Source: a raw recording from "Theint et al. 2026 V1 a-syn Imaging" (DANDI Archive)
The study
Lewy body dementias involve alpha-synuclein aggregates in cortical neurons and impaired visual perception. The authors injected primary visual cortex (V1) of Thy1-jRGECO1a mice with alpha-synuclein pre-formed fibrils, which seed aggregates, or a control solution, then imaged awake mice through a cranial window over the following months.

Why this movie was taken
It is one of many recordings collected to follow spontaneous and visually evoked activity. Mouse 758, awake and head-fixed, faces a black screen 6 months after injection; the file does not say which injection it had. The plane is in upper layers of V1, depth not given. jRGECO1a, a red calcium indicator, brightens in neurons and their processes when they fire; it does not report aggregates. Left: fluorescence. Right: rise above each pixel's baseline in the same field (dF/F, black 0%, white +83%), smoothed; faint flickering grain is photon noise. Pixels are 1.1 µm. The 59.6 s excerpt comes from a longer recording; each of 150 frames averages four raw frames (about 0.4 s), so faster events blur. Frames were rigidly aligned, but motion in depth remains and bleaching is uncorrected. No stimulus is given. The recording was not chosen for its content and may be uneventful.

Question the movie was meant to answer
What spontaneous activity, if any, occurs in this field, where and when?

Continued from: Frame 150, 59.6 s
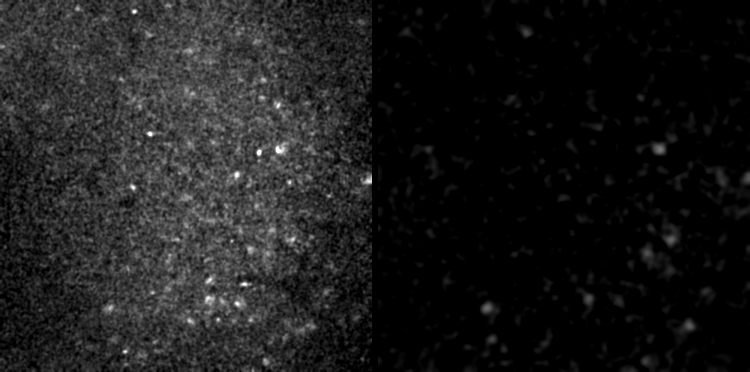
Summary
In upper V1, pyramidal neurons integrate thalamic, local and feedback input. When they fire, calcium enters, jRGECO1a brightens, then clearance dims it by half within about 0.2 s in these mice (PMC6181368). Without a known stimulus, two kinds of activity appear. Small sets of neurons or processes take brief turns, and the neuropil rises across the whole field four times: by about 18% at 3.6 s, 10% at 22 s, 10% at 34.8 s and 14% at 53.6 s, each for roughly 1 to 3 s. A structure below the puncta fired from 3.2 to 5.2 s and again with the rises at 22 and 34.8 s. Four lower-field neighbours peaked together at 9.6 s with a regional neuropil rise, and activity nearly lapsed around 23.6 to 27.6 s. A compact structure with an oblique tail responded very strongly at 30.0 s. A probable neuron at the right edge burst from 35.2 to 36.8 s, 49.2 to 50.4 s and 53.6 to 55.2 s, and more briefly at 4.0, 9.2, 13.6 and 40.4 s. By 59.6 s only weak sites remained. The diffuse signal ended 13% lower than it began, which bleaching could explain as readily as reduced input. The plane was displaced in depth from 15.6 to about 21 s and from 43.6 to 48.8 s.

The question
The movie answers largely. Spontaneous firing of discrete structures is sparse, staggered and mostly local, seen chiefly in the lower and right field, although the dim left side would hide weaker events. It is set against recurrent field-wide neuropil rises, 13 to 19 s apart. These are real: at 3.6 and 34.8 s the bright puncta kept their contrast, and depth displacement alone left neuropil near baseline. The other two fell near depth shifts, so movement and arousal probably contribute, but neither was recorded. Three other mice of the dataset, also of unknown treatment, show whole-field rises of about 10 to 19%, so nothing here suggests an abnormality. The best evidence for single-cell firing is the structure below the puncta at 3.2 to 5.2 s, the right-edge bursts and the alternating lower-field sites at 54.4 to 58.0 s. The two neighbours at 44.4 to 48.4 s appeared mainly because the plane moved. Many sites cannot be assigned to somata or dendrites, and spontaneous cannot be separated from visually evoked if an unlisted stimulus occurred. No injection effect can be inferred.

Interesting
1. Two cells seem tied to the shared events. The right-edge neuron fires within one frame of three of the four neuropil peaks, and the structure below the puncta joins three of four, yet most discrete structures do not. Such cells may receive more of the shared input, or be intrinsically bursty, since the edge neuron also fires between events. I am fairly confident of recurrence, moderately of coupling with so few events, and not of cause. Recentring on these cells with running and pupil tracking would test it.

2. At 30.0 s a compact structure and its oblique tail brighten together, perhaps one neuron's soma or thick dendrite and branch, with backpropagating spikes. Confidence is low to moderate. The strong peak at 51.6 s belongs to a different cell about 44 µm away, which had fired at 40.4 to 42.8 s. A depth stack and fast imaging of sparsely labelled cells would show continuity and timing.

3. The two bright puncta differ: the left stays compact, whereas the right enlarges and gains dF/F at 30.0 and 59.6 s. The left may be lysosomal indicator (PMC4846379) or lipofuscin, the right a similar deposit overlapping an active process. I am moderately sure they differ, but unsure of identity. Spectral imaging, LAMP1 staining and multi-plane recording would help.

